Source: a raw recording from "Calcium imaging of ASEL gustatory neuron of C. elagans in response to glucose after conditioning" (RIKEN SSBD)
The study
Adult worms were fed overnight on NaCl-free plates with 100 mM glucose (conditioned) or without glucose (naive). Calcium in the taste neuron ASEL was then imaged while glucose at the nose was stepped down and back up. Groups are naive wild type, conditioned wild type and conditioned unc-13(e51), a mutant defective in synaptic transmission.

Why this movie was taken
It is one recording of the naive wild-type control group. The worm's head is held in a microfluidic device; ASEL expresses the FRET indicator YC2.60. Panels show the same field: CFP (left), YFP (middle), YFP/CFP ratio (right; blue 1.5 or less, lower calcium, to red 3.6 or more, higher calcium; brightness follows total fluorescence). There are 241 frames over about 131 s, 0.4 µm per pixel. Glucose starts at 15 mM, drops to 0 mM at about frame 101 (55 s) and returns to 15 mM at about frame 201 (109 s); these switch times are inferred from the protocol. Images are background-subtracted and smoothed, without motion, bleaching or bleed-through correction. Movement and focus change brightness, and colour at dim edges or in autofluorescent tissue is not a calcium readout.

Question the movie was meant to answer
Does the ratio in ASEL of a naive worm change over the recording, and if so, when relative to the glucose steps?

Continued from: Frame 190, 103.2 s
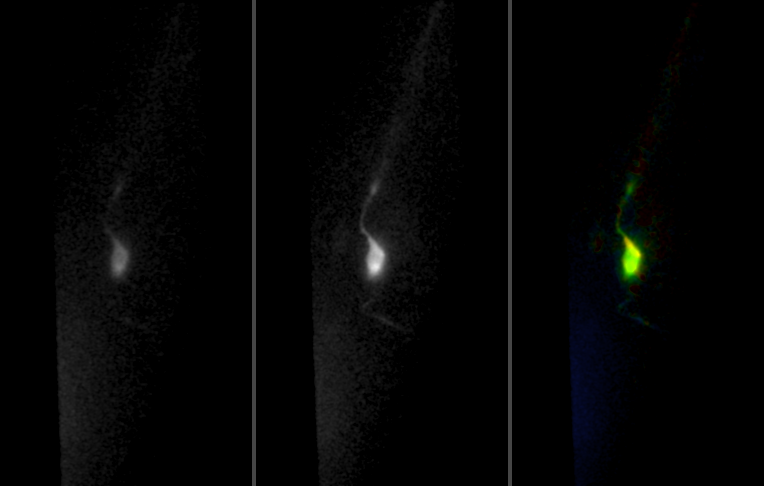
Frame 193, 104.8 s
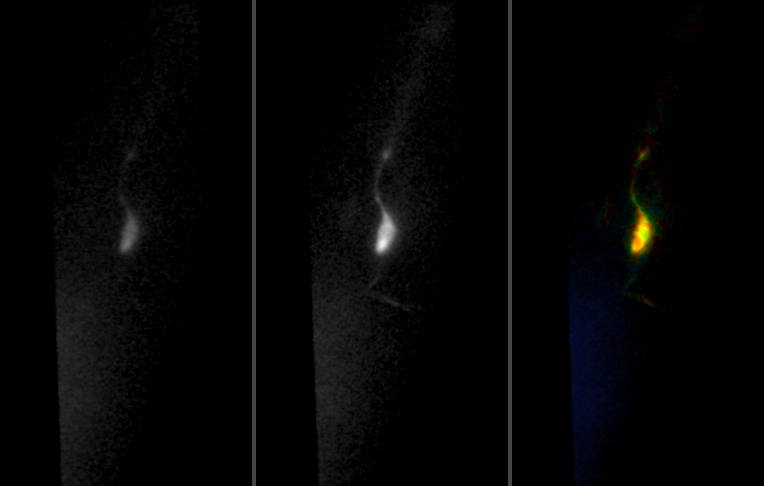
ASEL's new calcium rise keeps building in 0 mM glucose, confirming that it was under way well before the inferred return at about 109 s. The soma's ratio holds near 2.9 at 103.7 s, climbs clearly to 3.1 by 104.3 s and is slightly higher still at 104.8 s, especially posteriorly. It now lies well above the trough of 95.0 to 101.0 s but below the peak after glucose removal. Calcium entry, probably through voltage-gated channels, is still outpacing clearance; whether intrinsic excitability or synaptic input drives it cannot be told.

The head slides forward as this happens, carrying the soma and both processes. The high patches at the soma's ends and along the dendrite at 104.3 s are therefore probably misalignment, since those at the ends fade by 104.8 s while the cell body stays high. The axon-like process, which showed no clear rise at 103.2 s, now reads somewhat higher, weakly supporting a cell-wide signal. ASEL is thus likely to meet glucose return already active.

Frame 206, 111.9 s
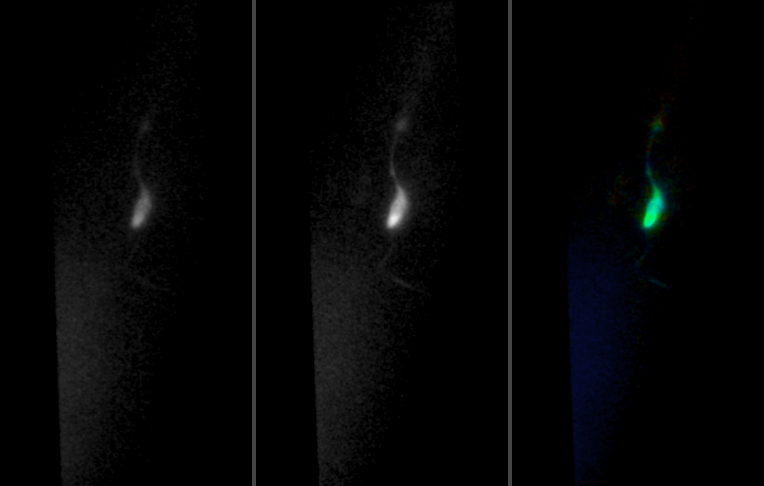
ASEL's spontaneous rise peaks and collapses around the inferred glucose return at about 109 s, with no new calcium rise visible in the first 3 s of restored 15 mM glucose. The soma's ratio peaks at about 3.2 near 105.4 s, is still high at 105.9 s, falls clearly by 107.0 and 108.1 s to about 2.45 at 109.2 s, and continues down more slowly to about 2.3, below mid-scale, at 111.9 s. The decay began nearly 3 s before the switch and was about three times steeper before it than after, so glucose probably did not start it, although it could have added to the later part. The earlier expectation that ASEL would meet the return still active was thus only partly right: it met it on the way down.

The dendrite and axon-like process fall too, and most of the soma's drop precedes the head's main forward slide at 110.8 to 111.9 s, favouring cell-wide clearance after entry weakened. The removal response appeared within about half a second of its inferred switch, so an equally prompt ON response now looks unlikely; a delayed one remains possible.

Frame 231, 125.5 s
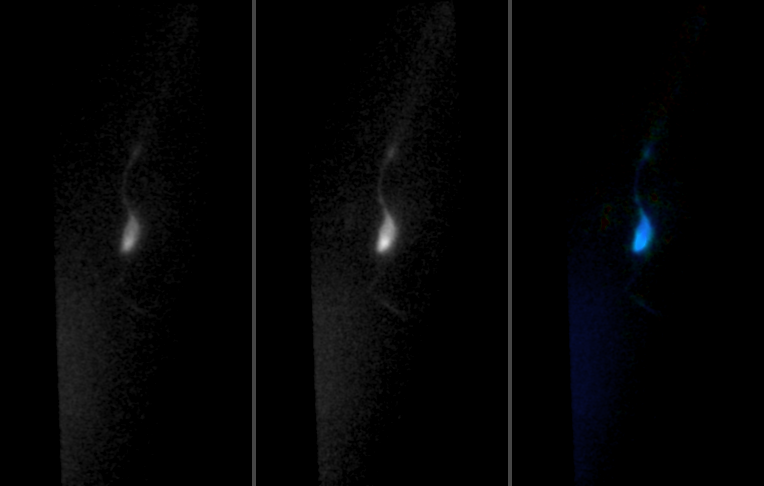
ASEL falls quiet over the first 16 s or so of restored glucose, with no ON response, so the delayed rise left open at 111.9 s has not appeared. The soma's ratio drops most quickly by 116.3 s, as its posterior end evens out with the rest, then sinks more slowly to near the bottom of the scale by 125.5 s. The dendrite and its spot fall with it, favouring a cell-wide decline. The soma slides backward, forward and backward again while the ratio keeps falling, so movement is an unlikely cause.

Clearance has probably outpaced a fading calcium entry, as after earlier rises. In this worm the decay began before the switch and a similar lull came before removal, so an ordinary pause would explain it. Three other naive worms in the dataset also sink to their low level after this step, however, which favours returning glucose helping to end the raised activity. The ratio only returns to its pre-removal floor of about 1.8, so faster YFP bleaching can have added little.

The posterior process is traceable around its bend at 114.1 to 116.3 s, again fitting one turning axon.

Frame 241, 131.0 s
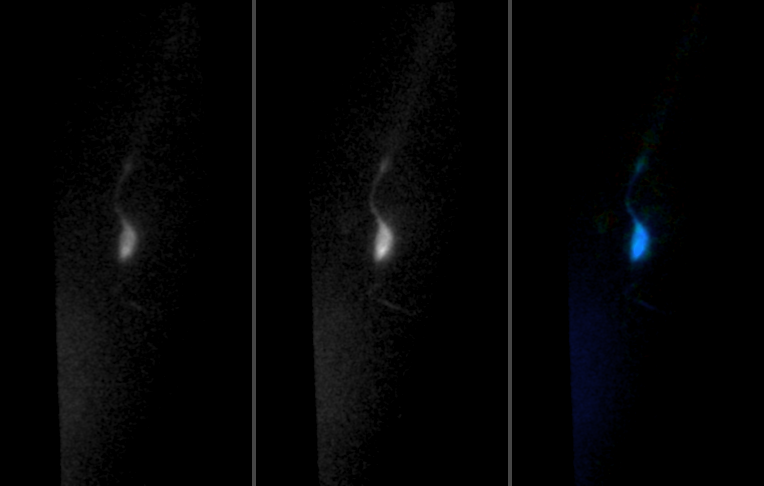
ASEL stays quiet to the end of the recording, so about 22 s of restored 15 mM glucose pass without an ON response. The soma's ratio remains near the bottom of the scale, at about 1.75, from 125.5 to 131.0 s, perhaps slightly lower and more uniform, as expected if calcium entry is weak and clearance has nearly reached baseline. The dendritic spot reads a little higher at 129.9 and 131.0 s, but it is dim and the soma does not follow. By 131.0 s the head retracts, bringing the spot closer to the soma and bowing the dendrite, without a matching ratio change in the cell body.

In this naive worm, then, ASEL's ratio does change: its largest rise follows glucose removal, but irregular rises occur before removal and again shortly before glucose return. This trial alone could not separate an OFF response from spontaneous activity, but three other naive worms in the dataset rise at the same step, which makes an OFF response to the removal switch very likely. What none of these recordings shows is whether glucose sensing, osmolarity, flow or synaptic input drives it in naive worms.

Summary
ASEL senses chemicals at its ciliated nose ending and signals through an axon to head interneurons. In other work, NaCl increases open cGMP-gated channels, and EGL-19 calcium channels regenerate the depolarisation (PMC6401061); here YC2.60 reported calcium during glucose steps in a naive worm. In constant 15 mM glucose, the soma's ratio peaked near 3.5 at about 1 s, rose again near 8 s, and made smaller rises around 18 and 31 s. It then fell to a low level, about 1.8, by 49 to 54 s. Within half a second of the inferred removal at 55 s the largest rise began; it filled the soma by 57 s and lasted to 62.8 s. Decay was interrupted by small rises near 70, 73 and 87 s and reached a trough at 95 to 101.6 s. Another rise began at about 102 s in zero glucose, peaked near 105.4 s and was falling by 106.5 s, before the inferred return at 109 s. ASEL then fell quiet until 131 s. Voltage-gated entry followed by pump-driven clearance would probably produce these transients, but neither was tested here.

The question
The ratio in this naive worm's ASEL clearly changes, and its largest change is locked to glucose removal: the soma is at 1.8 at 54.6 s, 3.5 by 57 s, and still 2.9 at 68.2 s. Three other naive worms from the dataset begin to rise at the same frame, so an OFF response to this switch is very likely rather than a chance fluctuation. Glucose return gives no rise here; the ratio is already falling from 106.5 s and is near the bottom of the scale at 131.0 s. The rises near 8, 18 and 31 s, and again near 87 and at 102 to 106 s, match no step. Switch times are inferred, but the shared onset supports them for removal. Movement did not track the ratio, and the floor before removal (about 1.8) nearly equals that at the end (1.75), so neither motion nor bleaching explains the main changes.

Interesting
1. ASEL makes repeated calcium rises without a scheduled stimulus. They could reflect intrinsic excitability, synaptic input or uneven flow. I am confident of the larger ones and fairly sure of the small ones. Before removal, two of three other naive worms also fluctuate clearly, whereas one conditioned unc-13 worm is nearly flat, which hints at synaptic input but is a single animal with different feeding. Longer recordings in constant glucose, in naive wild type and naive unc-13 worms, with a flow dye, would help separate these causes.

2. ASEL, known as a NaCl ON cell, rises after glucose removal, then rebounds near 70 and 73 s. I am confident in the first rise and its link to the switch, less in what the rebounds mean. One conditioned wild-type and one conditioned unc-13 worm rise at the same frame, so at least after conditioning the rise does not seem to need UNC-13-dependent release; direct sensing, an osmotic or a flow response remain. Repeated steps with osmolarity-matched and buffer-to-buffer controls, in wild type, naive unc-13 and tax-4 worms, would test this.

3. ASEL's longest clear lull follows glucose return. Here the fall began before the switch and a shorter lull preceded removal, but the other naive worms also settle to a low level after return, two of them after a brief bump at the switch. I am moderately confident that restored glucose helps end the activity. Randomised return times would test it, and a calcium-insensitive FRET control would exclude optical causes.

